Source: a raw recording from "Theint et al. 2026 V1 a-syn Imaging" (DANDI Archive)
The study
Lewy body dementias involve alpha-synuclein aggregates in cortical neurons and impaired visual perception. Thy1-jRGECO1a mice received alpha-synuclein pre-formed fibrils, which seed aggregates, or a control solution in primary visual cortex (V1), and were imaged awake through a cranial window over the following months.

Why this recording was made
It is one of many made to measure spontaneous and visually evoked activity. Mouse 595, head-fixed, faces a black screen 2 months after injection; the file does not say which injection it got. Two-photon imaging of upper-layer V1. jRGECO1a brightens in neurons and their processes when they fire; it does not report aggregates. Left: fluorescence, fixed contrast. Right: dF/F of the same field against each pixel's 30th percentile in the clip, black 0% to white +99%, smoothed, dim pixels damped; faint flickering grain is photon noise. Raw rate 10 Hz, 4 frames averaged (0.4 s per frame), 150 frames, 0 to 59.6 s, a 600-frame excerpt of 3000. Pixels 1.1 µm; each panel about 410 µm wide. Frames were rigidly aligned (largest shift 14 raw px); motion in depth remains and can mimic brightness changes. Bleaching is uncorrected.

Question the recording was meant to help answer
Does cortical alpha-synuclein pathology affect spontaneous neuronal activity in V1, and how?

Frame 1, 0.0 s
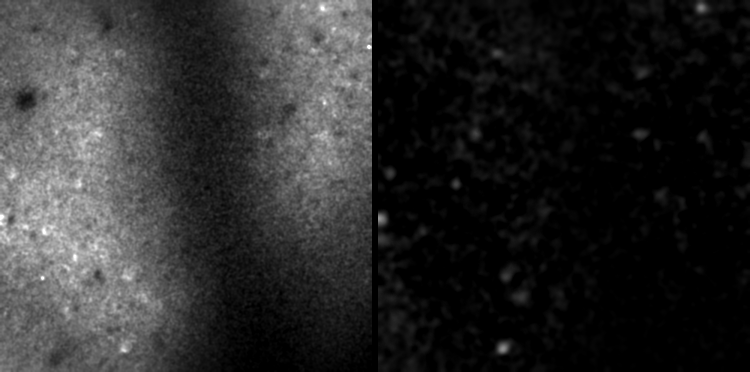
Upper-layer V1 is resting in a sparsely active state: a handful of roughly soma-sized spots stand above their own baselines, scattered on both sides of the field, while most of the tissue sits near baseline. These are probably individual pyramidal neurons that have just fired, since Thy1 drives jRGECO1a mainly in excitatory cells. Spikes open voltage-gated calcium channels, calcium binds the sensor, and fluorescence outlasts the spikes by hundreds of milliseconds, so each spot reports recent firing rather than single spikes.

The diffuse glow is neuropil, the mesh of dendrites and axons around the cell bodies. The broad dark band is most likely the shadow of a large surface vessel, whose blood absorbs and scatters light; little activity there means poor detection, not silent neurons. Small dark holes are probably penetrating vessels or unlabelled somata.

With only a black screen to view, firing should come largely from recurrent cortical and thalamic input, shaped by arousal and movement. In other work, fibril seeds recruit endogenous alpha-synuclein, much of it presynaptic, into aggregates that could disturb transmitter release and the excitation–inhibition balance. The experiment asks whether this changes spontaneous firing. One frame cannot show rate or synchrony, and this mouse's injection is unknown.

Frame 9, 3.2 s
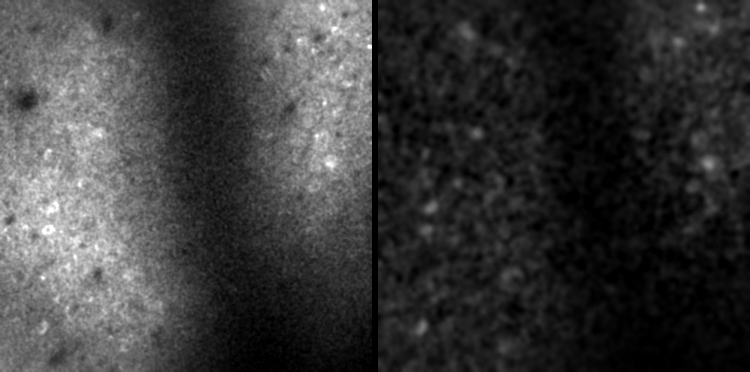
The network fell quiet and then seems to have fired together. The neurons that stood out at the start had mostly faded by 0.4 s and were near baseline by 1.2 s, as expected when firing stops and calcium is pumped out of the cytosol. A faint diffuse rise around 2.0 s came and went. Then, between 2.8 and 3.2 s, neuropil brightened to about 10–18% above baseline on both sides of the vessel shadow while scattered somata lit up with it. Some somata are rings, as expected when the sensor fills cytoplasm around a dim nucleus.

Most of the brightest cells differ from those at the start, so activity is moving among neurons. The shared rise probably reflects a brief burst of common recurrent or thalamic input, perhaps with an arousal change or movement; neither was recorded here. In other work, V1 neuropil fluctuations are coherent over at least 200 µm [PMC5519560], so a rise across the field is plausible. A shift in depth could also brighten the field, but the vessel holes keep their position and contrast, which makes refocusing the weaker explanation.

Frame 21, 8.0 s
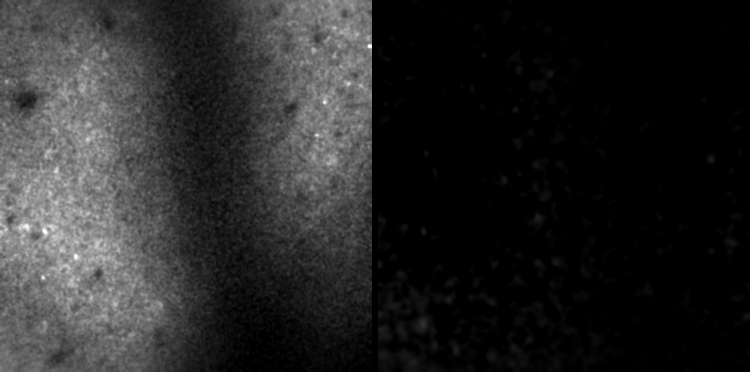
The network keeps firing in short, recurring bouts before its neuropil falls quiet at 8.0 s. Neuropil signal eases at 4.0 s, rises at 4.8 s, drops at 5.6 s, especially right of the vessel shadow, then rises most strongly there at 6.4 s, to about 20% above baseline. The two sides are only partly in step, so input is probably partly shared and partly local.

Individual neurons follow their own timing. One at the far left lights up at 4.8 s and fades over about 1.6 s. In other Thy1-jRGECO1a mice the signal halves in about 0.11–0.18 s after the last response [PMC6181368], so a fade this slow suggests the cell went on spiking at a falling rate. The right-hand neuron bright at 3.2 s is active again at 7.2 s while its neuropil is near baseline, so its signal is not just neuropil glow.

By 8.0 s neuropil is several per cent below baseline on both sides. A ring-shaped neuron on the left, bright from 6.4 to 7.6 s, dims to near rest at the same time. The vessel holes keep their contrast, so the quiet is most likely a real drop in shared input, with this cell falling silent too.

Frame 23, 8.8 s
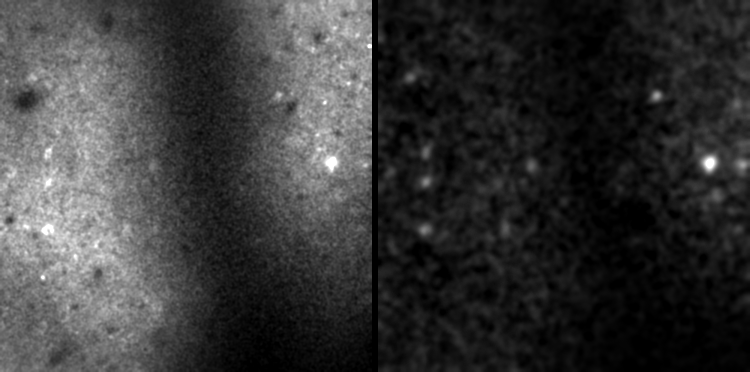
The network comes out of its lull, and a small set of neurons fires strongly while the surrounding neuropil recovers more modestly. The right-hand neuron shows this best: barely above baseline at 8.0 s, it rises to about half of the scale at 8.4 s and reaches the top (about +99%) by 8.8 s. Its neuropil gains only a few per cent in that last step, so this is most likely a real burst, with calcium entering faster than the cell can clear it.

Other neurons join at different times. On the left, one is already bright at 8.4 s and slightly dimmer by 8.8 s, when the cell below it lights up along with neurons beside vessel holes on both sides. This stagger suggests loosely shared drive, recurrent or thalamic, rather than one synchronous volley.

The left ring-shaped neuron brightens stepwise through 8.4 and 8.8 s as the neuropil returns. Its graded climb, with the vessel holes unchanged, fits renewed firing in that cell rather than a return of focus.

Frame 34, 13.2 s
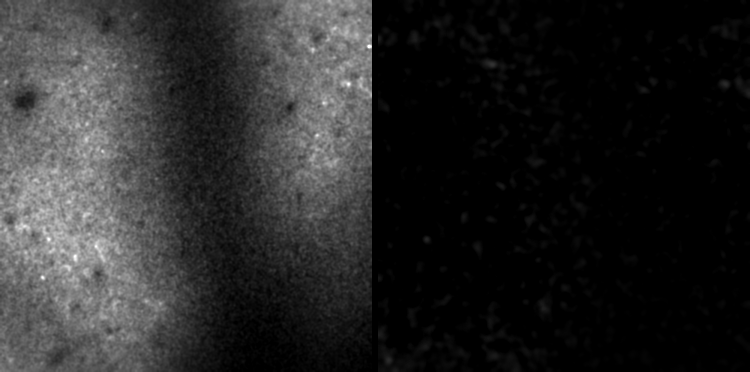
V1 passes through a staggered bout of firing, peaks in a brief shared event, then falls into another lull. The right-hand neuron stays bright to 9.2 s and has largely faded by 9.6 s; at 10.0 s a neighbour about 17 µm away fires. The left ring-shaped neuron still glows at 10.4 s, when the neuropil on both sides has sunk, so its activity is not just neuropil glow.

At 10.8 s neuropil jumps to about 13–18% above baseline on both sides of the vessel shadow, the broadest rise so far, and several lower-left neurons light up with it. Common input, recurrent or thalamic, is the likely cause. By 11.2 s the glow is ebbing, faster on the right, while a partly different group fires on the left, suggesting that local recurrent drive prolongs the bout there. One upper-left neuron bright at 11.2 s dims through 11.6 and 12.0 s, then brightens again at 12.4 s, so it fired at least twice; the right-hand neuron also fires again, more weakly.

By 13.2 s nearly every soma and the neuropil on both sides are at or below baseline, a lull about as deep as that at 8.0 s. The ring-shaped neuron is dark too, but the vessel holes are unchanged, so a drop in shared input is the simplest reading. Bleaching is too gradual to explain so abrupt a fall.

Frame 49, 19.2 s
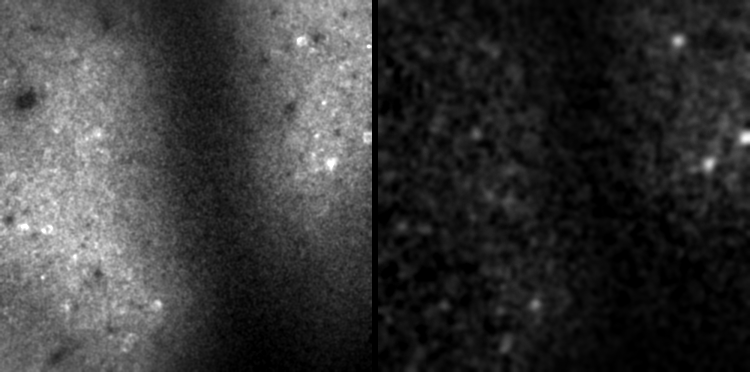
V1 leaves its lull by handing activity from one small set of neurons to another, ending with strong firing right of the vessel shadow. Neuropil recovers on both sides by 14.4 s, probably as shared input returns. Scattered left-hand neurons dominate at 15.2 s and a largely different set at 16.0 s, though one near the top stays active until 18.4 s, suggesting repeated firing rather than one decaying transient.

Neuropil ebbs by 17.2 s, yet two right-hand neurons light up, then fade by 18.4 s as calcium is cleared. At 19.2 s two of their neighbours, roughly 20 µm away, fire instead, while a neuron at the right edge climbs from faint to near the top of the scale within 0.8 s. Right neuropil rises with them, to about 14–18% above baseline against 7–9% on the left, which favours local recurrent or locally targeted drive.

The left ring-shaped neuron is visible again but with little dF/F, so it takes only a small part in this bout.

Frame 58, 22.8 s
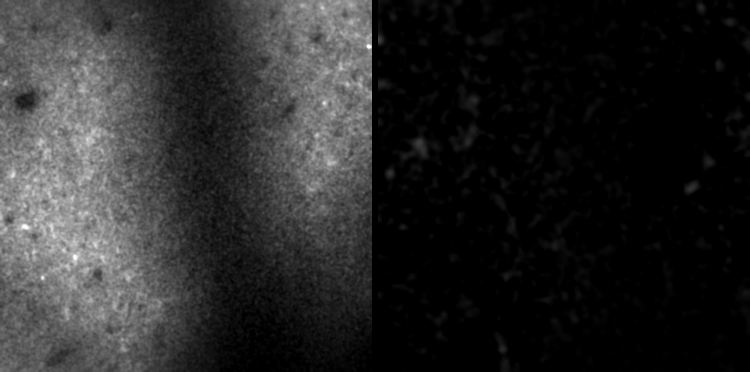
V1 drops out of its right-sided bout, recovers weakly, then falls to near silence. The right-edge neuron has mostly faded by 19.6 s, while the right-hand neuron nearer the top peaks only then and keeps a faint signal at 20.0 s. Neuropil on both sides falls with them and the left ring-shaped neuron dims, so shared input probably dropped as the local burst ended.

Activity then returns in a different form: a few lower-left neurons brighten at 20.4 s, and neuropil rises modestly on both sides from 20.8 to 21.6 s, with only weak somatic firing, including a close neighbour of the earlier right-hand cell. This suggests broad but weak shared input.

At 22.4 s the right-edge neuron and two at the far left light up, and all are nearly gone 0.4 s later. In other Thy1-jRGECO1a mice the signal halves in about 0.11–0.18 s [PMC6181368], so a brief burst can disappear between two frames here. The vessel holes hold their position and contrast at 22.8 s, so this quiet most likely reflects little firing and weak input rather than a loss of focus.

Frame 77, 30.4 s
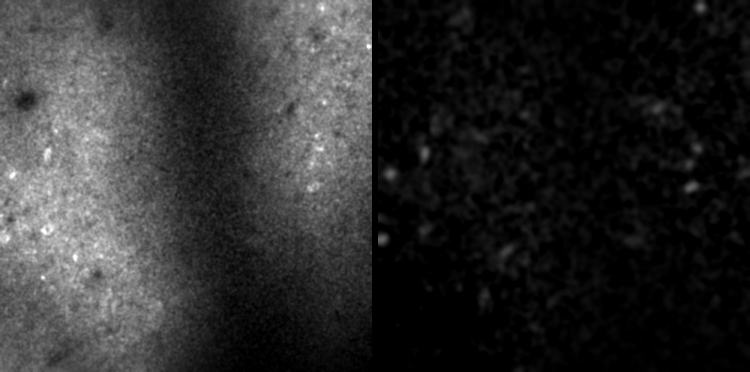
V1 climbs out of near silence through slow, weak rises, fires a brief shared burst, falls into its deepest lull so far, then restarts in a scattered set of neurons. Neuropil glow returns mainly left of the vessel shadow by 24.4 s and is broadest, on both sides, at 26.4 s, suggesting modest common input. Somatic firing stays sparse and changes hands: a right-hand neuron at 24.0 s, a lower-left one at 25.2 s, another right-hand cell at 26.4 s. The network is quiet again at 26.8–27.2 s.

At 28.4 s right-hand neuropil rises by about 10–13%, with less on the left, and at 28.8 s a few neurons on both sides fire, among them the left ring-shaped cell. By 29.2 s almost every signal has gone and neuropil sits 7–9% below baseline. The right-hand neuron still faintly visible then was bright at 28.8 s, so this is the tail of its own calcium transient. The vessel holes are unchanged, so input most likely fell.

By 30.4 s neurons on both sides are active, including a left-hand cell already bright at 28.0 s and the same right-hand neuron firing again, while neuropil recovers only modestly. This selective firing suggests sparse local drive.

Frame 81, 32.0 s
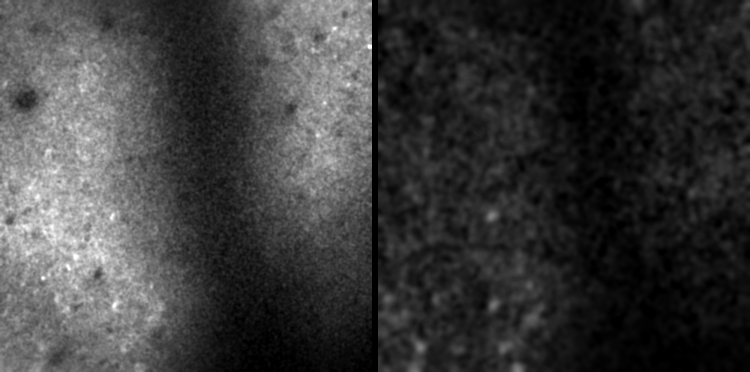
V1 keeps passing activity between small groups of neurons, then brightens broadly on both sides of the vessel shadow at 32.0 s. The cells active at 30.4 s mostly fade by 31.2 s, as calcium clearance predicts. Meanwhile, a neuron beside the large upper-left vessel hole flashes at 30.8 s while neuropil rises modestly, and at 31.6 s two lower-left neighbours light up as neuropil ebbs. These are most likely selective bursts.

By 32.0 s the 31.6 s pair has faded and different neurons stand out, one about 30 µm from the round cell of that pair. Neuropil rises almost equally, by about 12–14%, in upper and lower tissue on both sides, even lower-left tissue that had been below baseline. So even a rise points to input shared across the whole field, recurrent or thalamic. The left ring-shaped neuron dims as the glow spreads, so it does not follow the shared signal. The vessel holes keep their position and contrast, which makes a depth shift a weaker explanation, though a very small one cannot be excluded.

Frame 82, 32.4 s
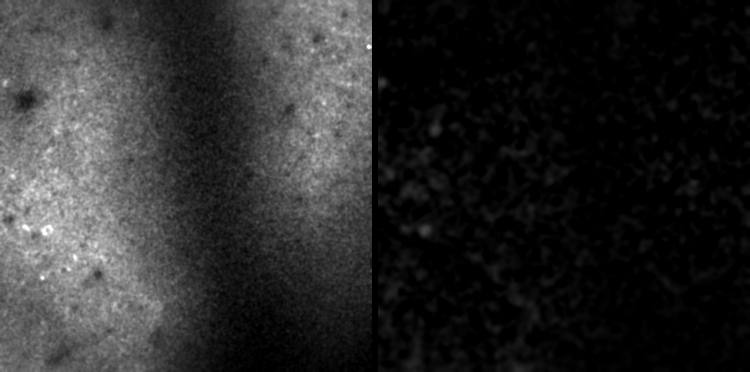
V1's broad brightening ends within 0.4 s, as a brief shared burst should. Neuropil falls to within about 2% of baseline on both sides of the vessel shadow, and the lower-left neurons that stood out at 32.0 s vanish together. The speed does not argue against firing: in other Thy1-jRGECO1a mice the signal halves in about 0.11–0.18 s after activity stops [PMC6181368], and the neuropil rise at 6.4 s lost much of its height just as quickly.

Meanwhile the left ring-shaped neuron brightens sharply, with a smaller bright neighbour beside it. The vessel holes and resting specks look the same in both frames, so this is probably modest firing in those cells rather than a return of focus. This neuron has now dimmed as neuropil rose and brightened as it fell, so its spiking is partly independent of the pooled input around it.

The shared input was therefore probably short, lasting no more than a few hundred milliseconds, and left sparse firing behind.

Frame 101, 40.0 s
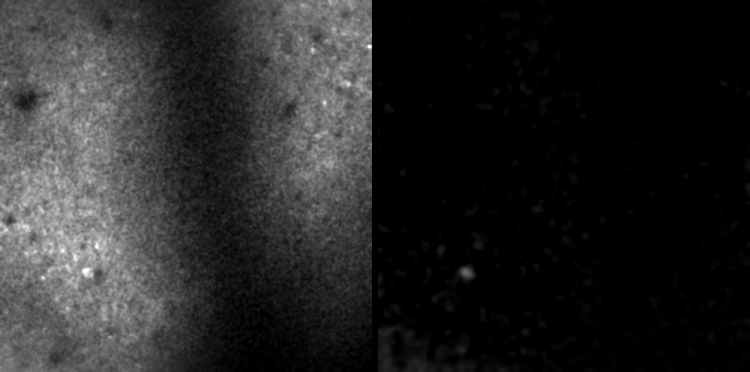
V1 stays in its sparse state, with strong bursts in single lower-left neurons, one left-sided neuropil rise and its deepest lull so far, before ending near silence with a single cell active. At 33.6 s several lower-left neurons stand out as rings while the familiar left ring-shaped neuron is dim. Two of them then take turns. The one below the lower-left vessel hole is brightest at 34.0 s, about 80% above baseline, and stays active to 34.8 s. A second, about 40 µm away, fires at 35.2 s and nears the top of the scale at 35.6 s.

Neuropil left of the vessel shadow rises by about 10% at 35.2 s, with several other left-hand cells, but only 3–4% on the right, so this drive was probably local. By 36.0 s almost everything is dark and neuropil is 6–11% below baseline; it stays low at 36.4 s. The vessel holes remain in place and sharp, so shared input probably fell.

Weak neuropil rises follow at 37.2 and 38.4 s. At 40.0 s a third neuron, about 30 µm from the 34.0 s cell and beside the same hole, stands out from a silent field. One cell bursting alone shows that spiking here does not need a visible rise in pooled input.

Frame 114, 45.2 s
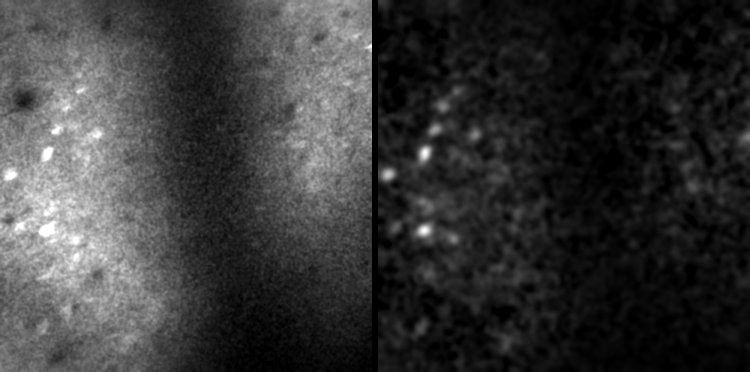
V1's left side moves from a quiet phase into its densest group of active neurons since the lull at 40.0 s, though the tissue is probably moving as it does so. The cell active at 40.0 s is gone by 40.8 s. Neuropil then rises weakly, in upper left tissue at 41.2 s and on both sides by 41.6 s, and ebbs by 42.4 s with almost no somatic firing, suggesting weak input that drove few cells to spike.

At 44.4 s three left-hand neurons stand out, one of them the familiar ring. By 44.8 s the uppermost has faded and a chain about 120 µm long has appeared; by 45.2 s the ring-shaped cell is at the top of the scale and left neuropil is 13–17% above baseline. Right-hand neurons stay mostly quiet and right neuropil rises less, so local recurrent or locally targeted drive is plausible.

However, somata look slanted and the right-hand puncta and small vessel holes blur from 44.8 s on, so a depth shift may have revealed some of these cells. The mouse probably moved. In other work running raises V1 responses during visual stimulation, but layer 2/3 excitatory neurons were largely unresponsive to it in darkness [PMC5030095], so with only a black screen movement need not be the cause of the firing.

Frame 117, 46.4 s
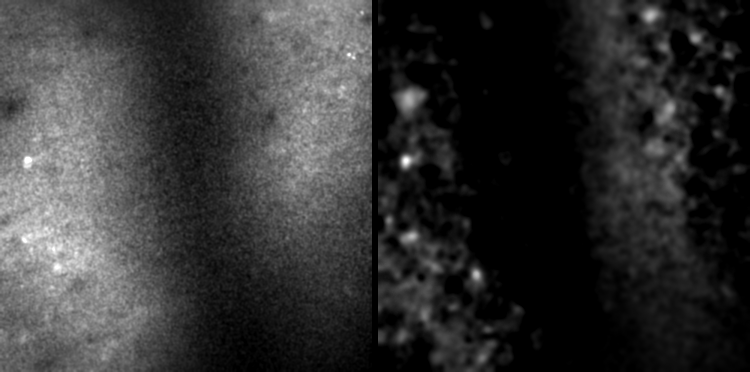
V1's left-hand bout is winding down while the cortex itself slides sideways, probably because the mouse moved. The chain loses its outer members by 45.6 s, with the far-left neuron gone too, and two small lower-left cells stand out by 46.0 s; blur may hide others. A few active cells persist: the brightest chain member, a dimmer lower ring cell and another just below it.

At 46.4 s these three cells, the vessel holes and the vessel shadow all move together by roughly 20–25 µm, mostly leftward. Their matched displacement shows the same neurons carried along, not new ones firing. The long bright strip beside the shadow is therefore displaced neuropil over formerly shadowed pixels, and the upper-left patch is tissue covering the old position of a vessel hole. The broad black area is largely the shadow's displacement, not silencing. Followed with the tissue, neuropil is close to baseline at 46.4 s except in lower left tissue.

At 45.6 s, in contrast, lower left neuropil was about 20% above baseline well away from the shadow, so that glow was probably partly real activity; a small opposite shift of the shadow explains only the brightening at its border. Fading of two of the tracked cells fits calcium clearance, but changing depth could contribute; the chain member stays bright.

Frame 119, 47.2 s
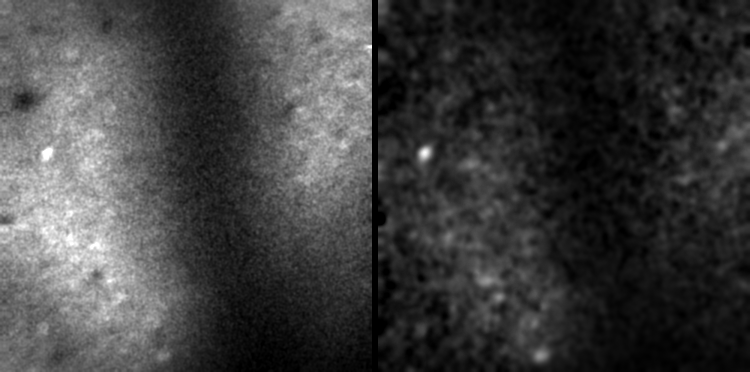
V1's neuropil brightens on both sides as the cortex slides back toward its usual position, while one left-hand neuron stays strongly bright. By 46.8 s the upper-left vessel hole and the three cells tracked earlier have returned together, so the neuropil strip beside the shadow disappears. Its disappearance in one step confirms that displaced tissue, not firing, made it.

The persistent upper-left cell, probably the brightest chain member, has a fainter neighbour about 30 µm above it at 46.8 s. By 47.2 s that neighbour and the two lower cells have faded, but the persistent cell keeps nearly the same fluorescence throughout, which is best explained by sustained spiking. A small vessel hole also sharpens at lower left, so focus is partly recovering.

Between 46.8 and 47.2 s neuropil rises by about 8–15% of baseline on both sides of the shadow, to 13–21% above baseline, and a cell near the lower end of the left tissue stands out. Shared input is probably returning, perhaps with a change in arousal, but the change in depth prevents a firm reading.

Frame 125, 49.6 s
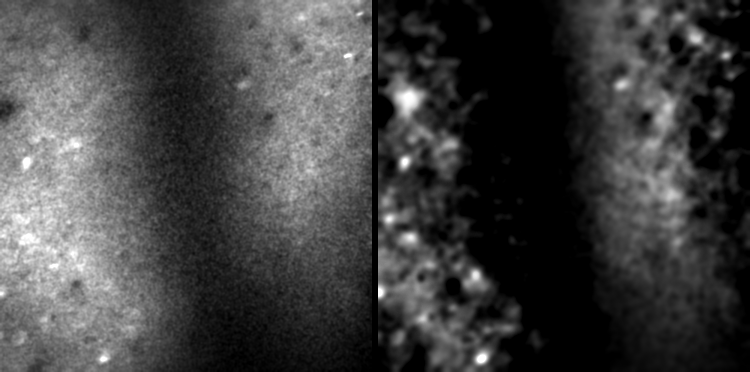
V1 enters its strongest shared activation so far, with left-hand neurons most active, before the cortex lurches sideways again. At 47.6 s neuropil reaches about 22–33% above baseline on the left and 16–25% on the right, dips at 48.0 s, then climbs again at 48.4 s. It is still 16–25% up at 48.8 s, when the vessel holes are sharper than at any time since the first lurch. Strong common input is therefore likely, though a slightly different depth could add to it.

At 47.6 s the persistent upper-left neuron is joined by two close neighbours above it and several lower-left cells. The neighbours fade by 48.4 s, and the familiar ring-shaped cell about 80 µm below stays bright to 48.0 s before dimming. The persistent neuron stays bright to 48.8 s while others come and go, which favours repeated spiking over one decaying transient. Right-hand somatic firing stays weak and brief despite the neuropil rise.

At 49.2 s small cells and vessel holes blur, probably as tissue starts to move. By 49.6 s the persistent neuron, holes and shadow have shifted together about 25 µm, mostly leftward, within a micrometre or two of the 46.4 s offset. The right-hand strip, black band and upper-left patch are therefore mainly displacement. So exact a repeat may owe something to how the frames were aligned. In tissue that can be followed, neuropil stays 12–23% above baseline.

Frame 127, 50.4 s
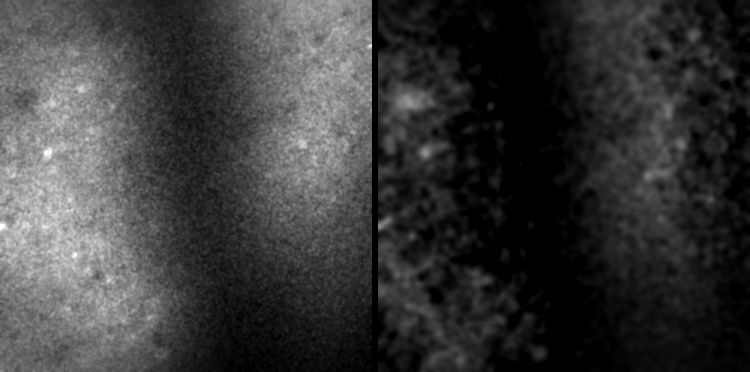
V1's shared activation weakens through the movement, but neuropil stays above baseline, and blur hides most somata. At 50.0 s the tissue is held about 25 µm from its usual place, much as at 49.6 s, and small cells are smeared into slanted streaks. The vessel shadow has moved about 10 µm further than the tissue, which widens the black band; the strip beside it is again shifted neuropil. Such a mismatch between a surface vessel's shadow and the deeper tissue suggests that the cortex tilted or sheared, not only slid. Followed with the tissue, neuropil is about 5–10% above baseline, down from 12–23%.

By 50.4 s the vessel holes, the probable persistent neuron and a small lower-left cell have moved back together by about 25 µm, while the shadow still lags to the left, so the right-hand glow near its border is mainly its displacement. The persistent neuron regains much of its fluorescence as the smear lessens, so blur, not calcium clearance, dimmed it. The large hole looks paler than before, so the tissue has probably not regained its usual depth. Neuropil away from the shadow is still about 8–15% above baseline. Fewer bright cells here cannot be read as the end of the bout.

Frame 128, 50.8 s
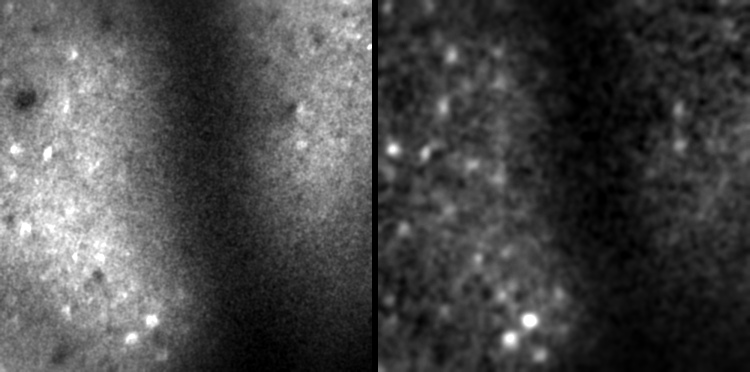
V1's shared activation resumes as the cortex comes back into focus: neuropil rises to about 20–27% above baseline on both sides of the vessel shadow, and many left-hand neurons stand out. The large upper-left vessel hole darkens sharply, so refocusing helps many small somata reappear. The brightest two, low beside the vessel shadow and about 30 µm apart, were barely visible at 50.4 s and now sit near the top of the scale, as a far-left neuron nearly does. Returning to the usual plane should restore cells only to baseline, so local bursts are likely unless the tissue settled at an unusual depth. The persistent upper-left neuron stays bright, while right-hand somatic firing remains weak.

The shadow also moves back rightward by about 15–18 µm while the vessel holes and persistent neuron hardly move. It uncovers left-hand neuropil at its border and re-covers the right-hand strip, so brightening and dimming close to its edges is not activity. Neuropil well away from those edges also brightens, by 12–20 points on the left and 5–10 on the right, so common input probably returned, though sharper focus may add to it.

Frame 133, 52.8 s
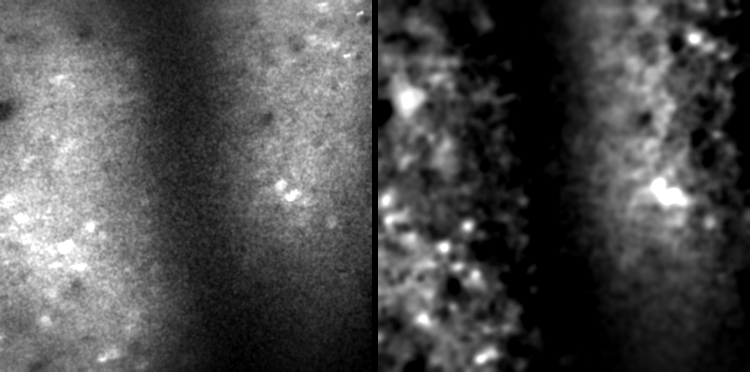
V1 stays in its strongest shared activation as left-hand neurons fire in turn, and then the cortex lurches sideways a third time. At 51.2 s another neuron, about 80 µm above the low pair, reaches the top of the scale as neuropil climbs to 25–35% above baseline on both sides. Its signal then falls step by step through 52.4 s, slowly enough to suggest continued spiking. One neuron of the low pair is bright at 52.0 s while its companion fades. Their different timing supports separate bursts over refocusing, although slanted streaks at 51.6 s show the tissue was moving. Neuropil dips at 52.0 s but is still 11–21% above baseline with the vessel holes fairly sharp, so the shared input eases without stopping.

By 52.8 s the holes and shadow have moved about 25 µm, mostly leftward, so the right-hand strip, black band and upper-left patch are displacement again. Followed with the tissue, however, neuropil is at its highest level so far, 22–45% above baseline. Two adjacent right-hand neurons are bright in the fluorescence itself, where only a faint glow preceded them; the lower one sits where a neuron flashed at 28.8 s, which favours real firing. Movement-related drive is possible, but a depth change may also contribute.

